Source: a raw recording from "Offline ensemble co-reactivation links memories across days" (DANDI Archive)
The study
The authors image dorsal CA1 of the mouse hippocampus through an implanted lens with a head-mounted miniature microscope, alongside EEG/EMG. Mice explore a neutral chamber, receive weak or strong foot shocks in another chamber two days later, and are then tested in the shock, neutral and a novel chamber; home-cage periods are also imaged.

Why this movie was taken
It is one of many recordings, collected to follow neurons across learning, rest and testing. It was not chosen for what it shows and may be uneventful. Here a wild-type adult male (Ca_EEG2-1) moves freely in the neutral chamber for the first time, without shocks. Neurons express GCaMP6f (brighter when calcium rises). Left: one-photon fluorescence, vessels dark. Right: dF/F against each pixel's 25th percentile in this clip, -3.5% (black) to +42.4% (white); active neurons are bright spots, but brain movement can also outline vessels. Excerpt of a 10 min session: 0 to 57.82 s, 173 frames about 0.34 s apart, each averaging 10 raw frames, so brief events are blurred. No motion or bleaching correction; scale not recorded; view may be rotated or mirrored. Freezing was scored from behaviour video at 7.3-7.8 and 8.4-8.9 s.

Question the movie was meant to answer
Which CA1 neurons are active, when and where in the field, while the mouse explores a new neutral chamber?

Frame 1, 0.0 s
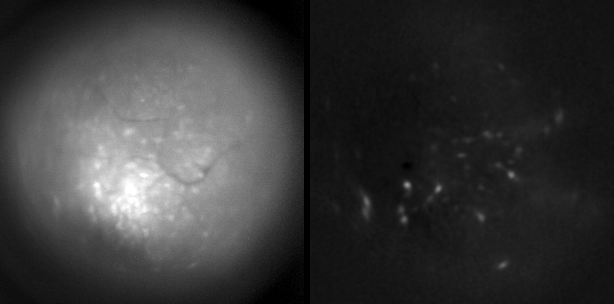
The CA1 network is sparsely active as the mouse explores a chamber it had not met before this session. The clip opens about four and a half minutes into the recording, so the first moments of exploration are already over. The likely signal sources are mainly pyramidal cells, whose packed bodies form a thin sheet in dorsal hippocampus; interneurons could contribute too, since the promoter is not given. CA1 pyramidal cells integrate CA3 and entorhinal input and, in other work, many fire in bursts at particular places. On a novel circular track, a quarter of place fields formed at the first visit and the average took about four minutes (PMC8775446), so a map may already be partly formed here. Each burst opens voltage-gated calcium channels, and GCaMP6f reports the calcium for some hundreds of milliseconds, so it trails the spikes. The recording asks which cells join in, and when, before any shock.

Right now roughly a dozen cell-sized spots stand above their own baselines, scattered rather than clustered, while most of the field is quiet. Several lie in or beside the brightest patch of raw fluorescence, yet most of that patch is dark in dF/F: its glow mostly reflects resting indicator, cell density and out-of-focus light, not firing. Stretched signals near the lens edge may be cells distorted by the optics. One small spot sits below baseline, perhaps a cell quieter than usual or a slight tissue shift. Thin dark vessels supply the tissue and serve as landmarks for brain movement.

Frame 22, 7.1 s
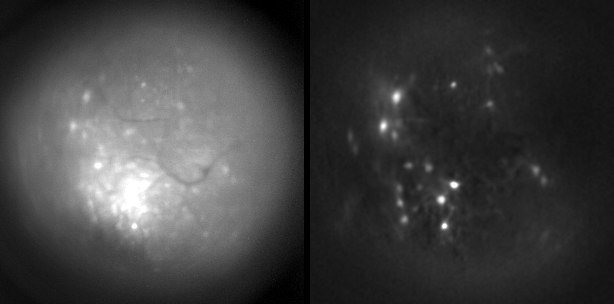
The active set of CA1 neurons turns over within seconds. A first group lights up within a third of a second of the start and peaks by 0.7-1 s, a second follows at 2-2.4 s, and activity sinks to a near-lull by 6 s. A largely different group then starts at 6.4 s; most of it is bright by 6.7 s and it is still growing at 7.1 s. It includes two bright cells outside the patch, toward the lens edge, with diffuse glow around them, probably neuropil or out-of-focus cells. Vessels stay in place, so these are calcium transients rather than brain movement.

The spot below baseline at 0 s now looks like a quiet neuron: a neuron at that site fires by 2.4 s, just after a close neighbour, then fades slowly to faint by 7.1 s. Its fluorescence takes about 4 s to fall to a third, against about 1 s for most cells here, so it probably kept firing. Another cell is bright at 0, 3.4 and 7.1 s with dim gaps between, so some cells fire repeatedly.

Sequential recruitment would suit a mouse crossing different places, but position is not given. The new group starts nearly a second before the first scored freezing bout, as body movement is falling, so freezing cannot be what triggers it.

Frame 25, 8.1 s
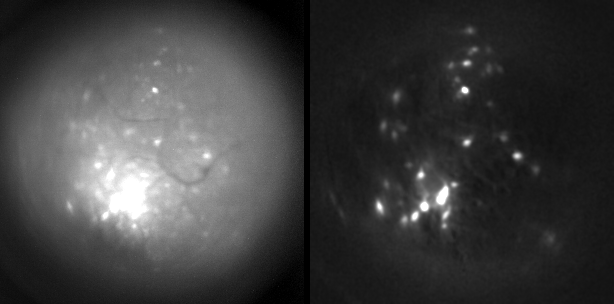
CA1 recruits a second, larger group of neurons while the earlier one decays. A small cluster away from the bright patch starts rising by 7.4 s, then about ten cells across the field appear together by 7.7 s, when roughly thirty are active at once, more than independent firing would give. Some, including one in the bright patch and one near the large vessel, are still climbing at 8.1 s. Meanwhile the two bright cells outside the patch fade steadily, as expected when firing stops and calcium is pumped out. Vessels hold still, so this is not tissue movement.

A round active cell in the bright patch becomes an elongated, saturated shape at 7.7 s. Probably an adjoining neuron has joined it, though its own proximal dendrite filling with calcium could look similar.

Most of this rise falls within the scored freezing bout (7.3-7.8 s), so CA1 is not silent during that brief pause, but recruitment had been building for about a second beforehand. It could reflect sharp-wave ripples as the mouse slows. In other work, mice exploring a new track also show synchronous CA1 firing tied to theta rather than to ripples recorded in the opposite hippocampus, most often when immobile (PMC12517686). Place- or sensory-driven firing from just before the pause fits too; the EEG would be needed to decide.

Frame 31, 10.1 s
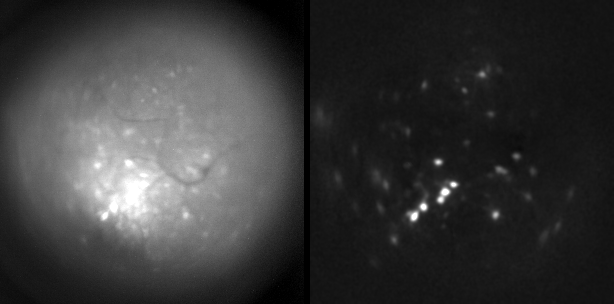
CA1 hands activity to a third set of neurons while most of the second set decays. The cluster away from the bright patch and the cell near the large vessel dim from 8.4 s, consistent with calcium clearance after firing stops. New cells then come up in steps. At 8.7 s, one lights up at the patch's margin and one beside the elongated pair brightens; by 9.1 s several more join, including one above the patch and another beside the vessel, and overall activity is back at its 8.1 s height. A cell on the far side of the patch climbs until about 9.7 s.

As the elongated shape dims, it separates into two round bodies, which supports the adjoining-neuron reading over a filled dendrite. A few patch cells stay bright throughout, probably through continued firing, and one near its margin brightens again by 9.7 s.

The first recruits fall in the second freezing bout (8.4-8.9 s), and the larger step follows its end. Body movement averaged over 7.7-9.6 s stays low and rises only afterwards, as activity declines, so resumed movement is an unlikely driver, although so coarse an average could hide a brief start.

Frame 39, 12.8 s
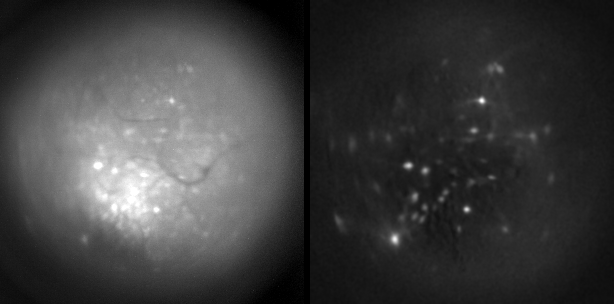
CA1 passes activity through two more sets of neurons, with no freezing scored. The diagonal row of patch cells stays bright to 10.4 s, then fades together from 10.8 s and is faint by 12.8 s, as expected if their firing stopped at about the same time. By 11.1 s other neurons have risen in and beside the patch. The one on its outer margin is the neuron that sat below baseline at 0 s. It peaks at 11.4 s and is still bright at 12.8 s while others from the same set have gone, so it probably kept firing. Faint glow and thin strands around another patch neuron from 11.1 to 11.8 s suggest calcium in dendrites or neuropil, though out-of-focus cells could contribute.

From 12.4 s recruitment spreads past the thin vessel, where one neuron climbs steeply by 12.8 s. Below the patch's outer side, a cell that had faded after 10.1 s flares within one frame, indicating renewed firing.

Fine dark ripples across the patch after 12.4 s suggest slight tissue movement, so the weakest spots there are less trustworthy. The strong, cell-specific rises remain convincing, but whether they mark places is unknown.

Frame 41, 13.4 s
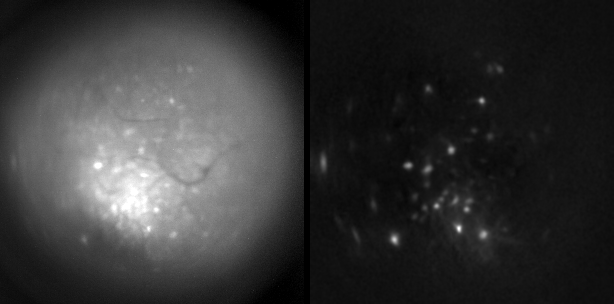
CA1 recruits a fifth set of neurons in two steps, and this time recruitment concentrates on the lower margin of the bright patch. By 13.1 s, one neuron beyond the thin vessel and another between the vessels begin to rise, and the second keeps climbing. At 13.4 s, several patch cells, a lens-edge cell and two bright marginal neurons come up within one frame. One of the marginal pair was already faintly active and now saturates; its neighbour was silent at 13.1 s. Diffuse glow and fine strands around them probably reflect active dendrites, neuropil or out-of-focus cells.

The neuron that flared below the patch peaks at 13.1 s, then dims, while the cell beyond the thin vessel and the long-active outer-margin neuron fade, consistent with calcium clearance. The haze across the field also drops, so some weak cells' fading may be shared background, perhaps neuropil, rather than their own decay.

The dark ripples are gone by 13.4 s, and the vessels hold position, so these compact rises are most likely real firing. Their shared onset suggests common input, but its trigger is unknown.

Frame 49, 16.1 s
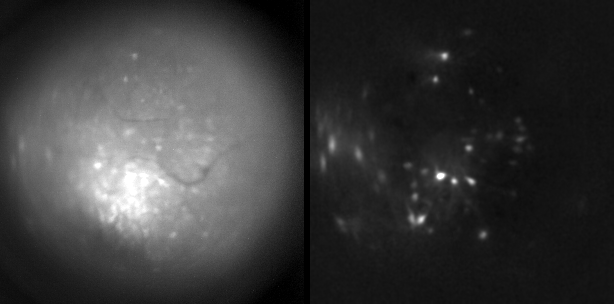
CA1 activity moves from the patch's lower margin to a widely spread set, including a dense group of neurons near the lens edge. The earlier marginal pair peaks about a frame apart, and one cell has faded by 14.5 s while the other stays moderately bright, suggesting continued firing. Cells in the patch and beyond the large vessel come up by 14.5-14.8 s. By 15.1 s many lens-edge signals rise together within broad haze, so neighbouring cells and probably neuropil or out-of-focus neurons share an active phase; two strengthen again at 16.1 s.

Two neurons above the thin vessel appear by 15.8 s and brighten. Beside the large vessel, one cell is already bright at 15.8 s and saturates at 16.1 s, when its middle neighbour appears within one frame. Lower in the patch, a cell that had been fading fires again, joined by a probable neighbour.

Dark ripples at 14.5 s suggest brief tissue movement, but the later rises are localized while vessels hold position, favouring calcium transients. Changing place input could produce this turnover, though position is unknown.

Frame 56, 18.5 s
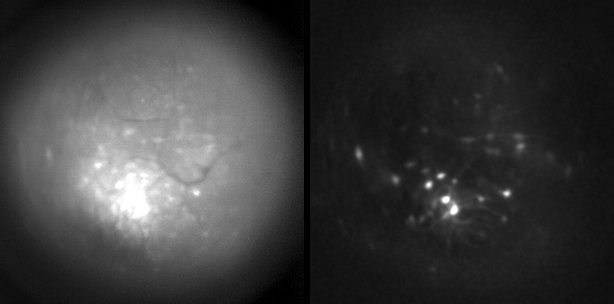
CA1 passes activity from the lens-edge group to a new set centred on the bright patch. The lens-edge neurons and haze peak at about 16.5 s and fade by 17.8 s, as do the two cells above the thin vessel, consistent with calcium clearance. Lower in the patch the paired cells trade places, one brightening by 16.8 s as the other dims. The saturated neuron beside the large vessel stays bright throughout, probably through continued firing.

New recruitment comes in steps: two neighbouring cells beyond the thin vessel and one inside the large vessel's curve by 17.8 s, then a patch neuron and one below the large vessel climbing steeply by 18.2 s. At 18.5 s a second patch neuron saturates beside the first, and fine strands radiate around the pair. These are probably calcium-filled dendrites, perhaps basal ones, though axons or a focus shift could contribute. One lens-edge cell brightens again, suggesting renewed firing.

Dark ripples at 17.5-17.8 s indicate tissue movement, so weak signals then are doubtful; the strong cells persist after the ripples subside.

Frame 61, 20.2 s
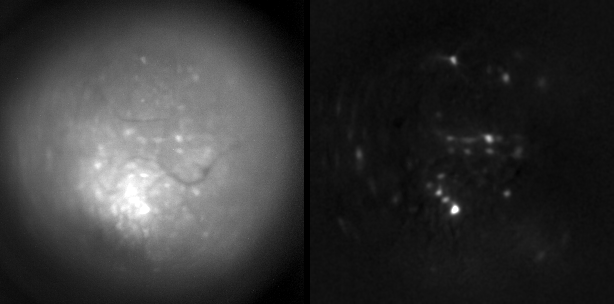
CA1 shifts most of its activity out of the bright patch to neurons between the two vessels, then beyond the thin vessel. One cell between the vessels flares within one frame at 18.8 s and fades as weaker neighbours appear. A cell in the adjoining row brightens by 19.2 s and then simply decays, while a different neuron beside it in the row rises at 20.2 s, so the row is recruiting neighbours rather than firing one cell twice. Beyond the thin vessel, one neuron rises by 19.8 s, and another goes from faint to bright by 20.2 s with a short side process, probably a filled dendrite.

In the patch, one of the saturated pair stays saturated, probably through continued firing, while its partner, the cell below the large vessel and the lens-edge cells decay. The radiating strands vanish by about 19.5 s despite that saturated body. They may have belonged partly to the fading partner, or thin dendrites may have cleared calcium faster; a focus shift remains possible.

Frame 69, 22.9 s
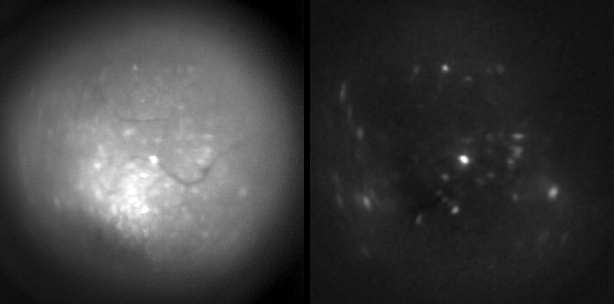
CA1 moves activity through several spatially separate groups, with no freezing scored. A lens-edge pair flares within one frame at 20.5 s amid haze, probably neuropil or out-of-focus cells. Between the vessels, the row's brightest neuron fades as neighbours join by 21.2 s, then a cluster beside the large vessel peaks at 21.9 s. Two of its cells show fine strands reaching back toward the row, probably calcium-filled dendrites. The strands disappear by 22.5 s while the bodies still glow, which fits faster calcium clearance in thin processes, though dim strands may simply drop below detection.

The long-saturated patch neuron now declines steadily, so its firing probably stopped or slowed. By 22.5 s neurons along the opposite lens edge are active, and a cell at the large vessel's patch-side end is climbing; it saturates at 22.9 s, suggesting a strong burst. Beyond the thin vessel, a neighbour brightens after the earlier cell fades, so this is recruitment, not renewed firing. Vessels stay put, favouring neuronal turnover.

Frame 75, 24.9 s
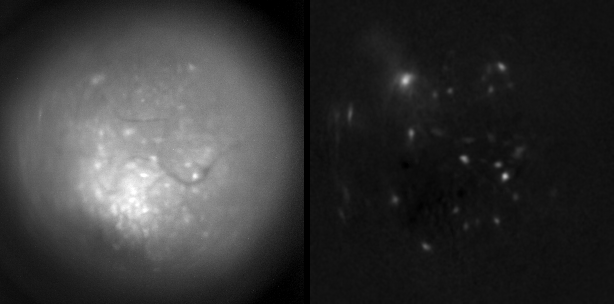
CA1 passes activity between neighbouring neurons beside the large vessel, then recruits cells beyond the thin vessel. The neuron at the large vessel's patch-side end dims slightly, then strengthens at 23.9 s before declining, so a second burst probably prolonged its calcium signal. Its neighbour inside the vessel's curve rises at 23.2 s and saturates by 23.5 s. As that cell fades, another at the bend goes from faint to saturated by 24.2 s. These staggered peaks could reflect successive place inputs, though nearby CA1 cells need not share place fields in other work, and position is unknown.

Lens-edge neurons flare at 23.5 s and fade within about a second. Beyond the thin vessel, one cell peaks at 23.9-24.2 s; then a source builds over three frames inside a broad halo, probably a neuron with active neuropil or out-of-focus neighbours.

Dark ripples at 23.9-24.2 s indicate tissue movement, so weak signals then are doubtful. The halo source keeps brightening as the ripples subside, supporting a calcium rise.

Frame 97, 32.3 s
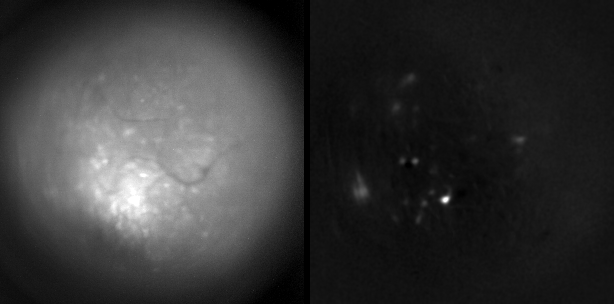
CA1 passes activity from the large vessel back into the bright patch, and one patch neuron then stays active for seconds. The cell inside the vessel's curve that fired before 24 s fires again, saturating at 25.5 s and dimming from 26.2 s. At 27.6-28.2 s about ten neurons in and around the patch become active together, with a diffuse halo at its upper outer side, so this is a shared active phase. The strongest, high in the patch, saturates from 27.9 s beside a weaker neighbour. It holds until about 30 s and is faint by 32.3 s, so repeated bursts probably preceded its calcium decay, and another close neighbour peaks at 31.3 s.

The weaker neighbour occupies the site that was below baseline before firing and is dark again at 32.3 s. This fits a neuron often active in the clip, whose raised 25th-percentile reference makes silence look negative.

Beyond the thin vessel, the halo source fades by 26.9 s but brightens at 27.6 s and again at 29.9 s, suggesting renewed firing. By 30.9 s a pair near the large vessel's outer limb shows fanning strands, probably dendrites. A neuron in the patch's core saturates from 31.6 s, again with radiating strands, and leads the few cells still active at 32.3 s. It is one of the pair that had strands at 18.5 s, so those strands probably belonged at least partly to it.

Strong ripples at 25.2-27.6 s mark tissue movement, making weak patch signals then doubtful.

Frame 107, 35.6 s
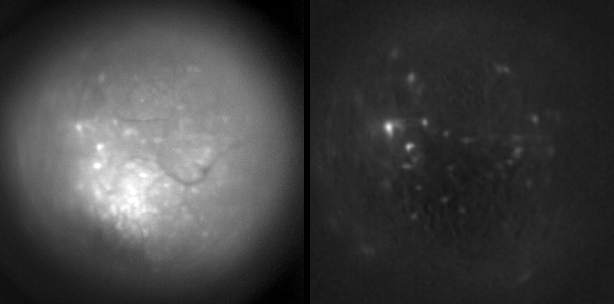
CA1 passes activity from the patch's core to neurons inside the large vessel's curve, then to the patch's upper margin, with no freezing scored. The core neuron dims steadily from 32.3 s and is faint by 35.6 s, probably because its firing slowed or stopped and calcium cleared. By 33.3 s one cell inside the curve flares within haze; its neighbours brighten by 33.6 s, when a lower-patch cell, one below the patch and one beyond the thin vessel also peak, and the whole set then fades. High in the patch, a neuron appears by 34.6 s and is bright at 35.0 s, as another rises at the thin vessel's end. A third, beside it at the patch margin, goes from faint to bright by 35.6 s.

The below-baseline site disappears at 35.6 s as a compact cell there brightens in raw fluorescence, though its dF/F stays weak. This supports a frequently active neuron resuming firing against its own raised reference. Ripples and a field-wide haze at 35.6 s suggest movement or shared background, making weak signals doubtful, but neither easily explains such compact brightening.

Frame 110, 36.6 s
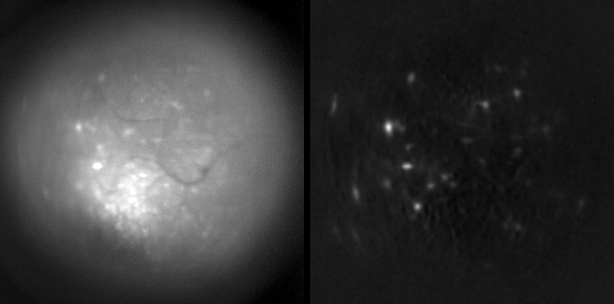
CA1 keeps its patch-margin neuron strongly active while recruitment spreads to the lower patch, the lens edge and beyond the thin vessel, with no freezing scored. The margin cell saturates more broadly at 36.0 s and stays bright, so its firing probably continued. Its upper-patch neighbour and the neuron at the thin vessel's end both fade by 36.3 s, consistent with calcium clearance.

The formerly below-baseline neuron now rises clearly in dF/F, from weak to bright by 36.0 s, and stays high. This strengthens the reading that it resumed firing against a raised reference.

A lower-patch neuron brightens by 36.3 s. At 36.6 s two cells beyond the thin vessel come up within one frame, one with a thin bent process, probably a calcium-filled dendrite. Stretched signals on one lens edge brighten too, as one on the opposite edge fades.

The haze recedes, so some weak fading may be shared background. Ripples persist in the patch, making its faintest new spots doubtful.

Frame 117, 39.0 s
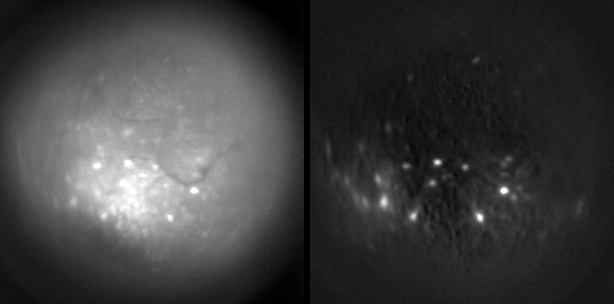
CA1 passes activity through the bright patch in quick steps, then outward to its lower side, the tissue just below the large vessel and the lens edge, with no freezing scored. Two adjacent patch neurons brighten together at 37.0 s and fade after 37.3 s. By 38.3 s three others nearby, including one at the large vessel's end, are bright or saturated, then decline as calcium clears. From 38.7 s a cell below the vessel and two along the lower patch climb steeply, while lens-edge neurons strengthen within haze, probably neuropil or out-of-focus cells.

The patch-margin neuron fades steadily, so its long firing has probably stopped. The formerly below-baseline neuron has halved in dF/F since 37.3 s but remains well above its reference. It still looks bright in raw fluorescence, where the display is close to its ceiling and would hide much of the fall, so this adds nothing for or against a raised reference.

Beyond the thin vessel, one cell peaks by 38.3 s with a fine trailing process, probably a dendrite or axon. Ripples from 38.3 s suggest slight movement, but the saturated, cell-specific rises remain convincing.

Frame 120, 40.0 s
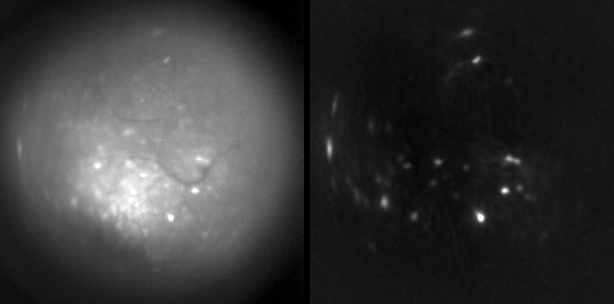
CA1 winds down its patch and lens-edge groups while two neurons stay strongly active and new firing appears beyond the thin vessel, then beside the large one, with no freezing scored. The lower-patch neuron nearer the large vessel saturates by 39.3 s and remains so, probably through continued firing. Fine strands around it, probably calcium-filled dendrites, weaken by 40.0 s while the body stays bright. The cell below the vessel also stays saturated, dimming only slightly, but most other patch cells fade gradually, consistent with calcium clearance.

Beyond the thin vessel, a faint neuron rises again at 39.7 s with a curved trailing process, probably a dendrite or axon, as another source appears farther toward the lens edge. At 40.0 s an adjoining pair inside the large vessel's curve and a stretched lens-edge signal brighten sharply within one frame.

The ripples are gone by 39.3 s, so movement is unlikely to explain these rises. The haze also recedes, so shared background may contribute to the weakest fading.

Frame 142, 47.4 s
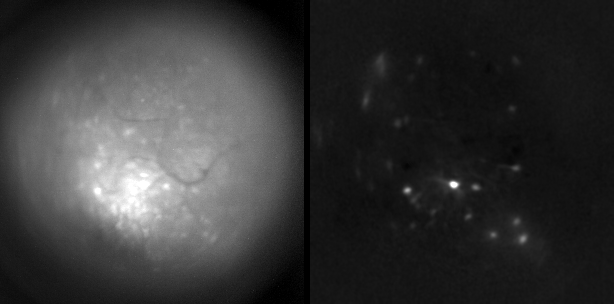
CA1 hands activity across the patch, nearly falls quiet, then recruits new groups, with no freezing scored. By 41.0 s an upper-patch neuron that fired at 38.3 s saturates again while the two long-active lower cells fade, probably because their firing slowed or stopped. At 42.0-42.4 s activity is broad: cells beside the thin vessel's end and at the large vessel's patch-side end saturate, and many outer-patch neurons join. Most are faint by 43.7 s, so this was a brief shared active phase.

The thin-vessel neuron fires again from 44.4 s, saturates by 44.7 s and is already declining at 45.0 s. As it fades, an outer-patch cell saturates at 46.1-46.4 s, then yields to a saturated core neuron with fine strands, probably calcium-filled dendrites. A small group below the large vessel also lights up.

The often-active patch-margin neuron drops below baseline again by 47.4 s, further supporting a raised reference. Ripples at 41.3-42.0 s mark tissue movement just as the broad phase begins, so its weakest signals are doubtful. The saturated cells, and outer-patch cells still bright after the tissue settles at 42.7 s, are convincing, as are the later rises.

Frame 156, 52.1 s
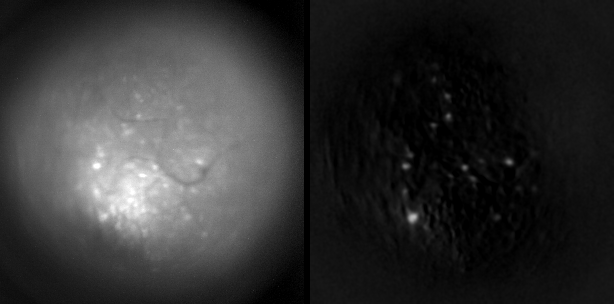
CA1 moves activity from the patch's core to its outer side, then builds to a broad active phase that includes the large vessel's curve and finally the thin vessel, with no freezing scored. The core neuron stays saturated at 48.1 s, then declines. By 48.7 s the outer-patch cell, which had dimmed, saturates, indicating renewed firing, and an upper-patch neuron flares briefly at 49.1 s. From 49.4 s the lower patch, the tissue below the large vessel and the outer field join within haze, and total activity peaks at 50.8 s although the mouse's body is nearly still.

The often-active margin neuron goes from below baseline at 49.1 s to bright by 49.8 s, peaks near 50.1 s and still glows strongly in raw fluorescence at 52.1 s. Such a clear swing at one site strongly supports the raised-reference reading.

At 50.4 s a neuron inside the large vessel's curve saturates with a tapering process, probably a calcium-filled dendrite. From 51.1 s a trio lights up around the thin vessel and a lower-patch cell strengthens; only the latter stays bright.

The tissue shifts by 50.8 s and stays displaced, and the whole field dims from 51.4 s, suggesting movement, a focus shift or less shared neuropil signal. Weak signals and the final fading are therefore uncertain, though the trio is too compact to be displacement alone.

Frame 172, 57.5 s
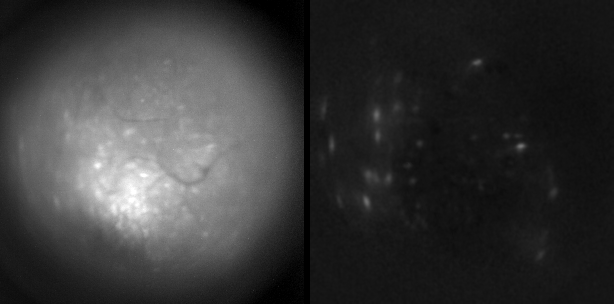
CA1 concentrates its firing in a few neurons inside the large vessel's curve, then recruits a broad ring of lens-edge cells, with no freezing scored. The lower-patch neuron fades by 53.1 s as two neurons in the curve saturate amid faint strands, probably calcium-filled dendrites or neuropil. Both dim by 53.8 s, but the one farther from the bend saturates again at 54.8 s, indicating renewed firing, while its partner keeps declining. Cells at the vessel's patch-side end brighten and then fade by 57.5 s.

By 56.5 s stretched lens-edge signals rise on the patch's outer side and the opposite edge. At 57.5 s the active set has changed again, including a neuron beyond the thin vessel. Changing place input could drive this, but position is unknown.

The often-active margin neuron sinks slowly toward its raised reference. The ripples fade and the dark background lifts by 55.8-57.5 s, favouring movement or a focus shift for much of the earlier drop, though returning neuropil activity could contribute.

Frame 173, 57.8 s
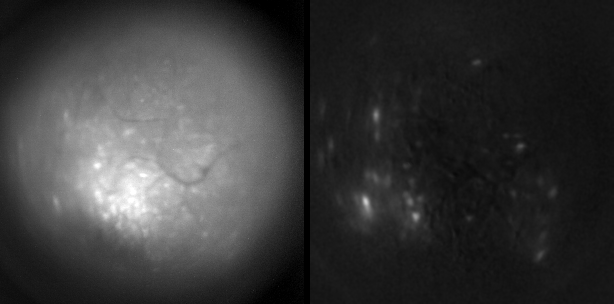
CA1 ends the clip by recruiting new neurons at the bright patch's lower margin, while one lens-edge cell fires more strongly. That stretched edge neuron, already active at 57.5 s, brightens sharply within one frame and also stands out more in raw fluorescence. The halo around it probably comes from active neuropil or out-of-focus neighbours. At the patch margin, one compact cell and a small group just above it go from faint or silent to clearly active in the same frame, suggesting shared or closely timed input.

Most of the previous set dims, including the neuron beyond the thin vessel, the one inside the large vessel's curve and the outermost edge cells. This fits calcium clearance after firing stops, but ripples return across the central field and along the large vessel, so movement may exaggerate the weaker losses. The strongest new signals are compact and remain convincing as calcium rises, though the recording ends before their decay can confirm it.

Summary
CA1 neurons fire sparsely, about ten at a time, and the active set keeps changing within seconds. The clip begins about four and a half minutes into the recording. Most signals probably come from pyramidal cells driven by CA3 and entorhinal input. Spike bursts admit calcium, and GCaMP6f brightens, then falls to a third in about 1 s in a typical cell as calcium is cleared. A first group peaks at 0.7-1 s and activity nears a lull by 6 s. Recruitment from 6.4 s then builds the clip's strongest phase, with roughly thirty cells active at 7.7 s and high activity to about 9.7 s. At 13.4 s activity concentrates on the bright patch's lower margin, at 15.1-16.5 s near the lens edge, and at 18.5 s back in the patch. It then passes between the vessels (18.8-21.9 s) and, by 24.9 s, beyond the thin vessel. Later phases include patch groups at 27.6-28.2 s, patch and edge firing at 39.0 s, broad phases at 42.0-42.4 and 50.8 s, near-lulls at 43.7 and about 54 s, and edge and patch-margin recruitment at 57.5-57.8 s. Some cells stay bright for seconds or fire repeatedly. Apart from the early peak, activity shows no steady trend, and it does not follow the coarse measure of body movement.

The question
Partly. The movie shows when and where signals rise: in the patch (7.7, 18.5, 27.9, 39.0 s), on its lower margin (13.4, 57.8 s), beside the large vessel (16.1, 24.2, 54.8 s), beyond the thin vessel (24.9, 36.6 s) and near the lens edge (16.1, 39.0, 57.5-57.8 s). Compact, saturated bodies while the vessels hold still are the firmest evidence of firing. Weak signals during tissue movement (25.2-27.6, 41.3-42.0 and 50.8-55.5 s, the largest) are uncertain, and field-wide dimming may deepen the lull near 54 s. Cell type, spike timing and the full active population cannot be read from these frames. Without position, the turnover cannot be called place coding, and without another chamber, it cannot be tied to novelty.

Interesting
1. One neuron at the patch's outer margin alternates between below baseline (0, 24.9, 47.4-49.1 s) and bright (2.4, 11.4, 28.2, 36.3, 50.1 s). It is clearly active in about half the frames, more than any other cell measured, and most of its transients take 2.4-4 s to fall to a third. It may be unusually excitable, or an interneuron. I am confident its reference is raised by frequent activity, but unsure of its type. Motion-corrected traces over all sessions, plus a cell-type label, would test this.

2. Lens-edge neurons repeatedly become active together within haze (15.1-16.5, 39.0, 56.5-57.8 s), but mostly different cells take part each time. A few recur: one stretched source is active at 0, 11.1, 22.9, 38.0 and 56.5-57.8 s. This looks more like individual cells rejoining within shared neuropil glow than one fixed ensemble. Confidence is low because optics and movement affect the edge. Source extraction with background removal, then shuffled correlations against position, would help.

3. The strongest recruitment surrounds the first freezing bout (7.3-7.8 s): more cells are active at 7.7 s than when each cell's activity is shuffled in time. It starts about a second before the pause, as the mouse slows, so the pause does not start it. This could be ripple-linked, theta-linked synchrony, or lingering place or sensory drive. Excursions above chance also occur in this mouse's home-cage and shock-chamber recordings, so they are not special to this chamber. The rise is clear, but its cause is not. Aligning full-rate traces to many pauses and to hippocampal field-potential ripples would test it.

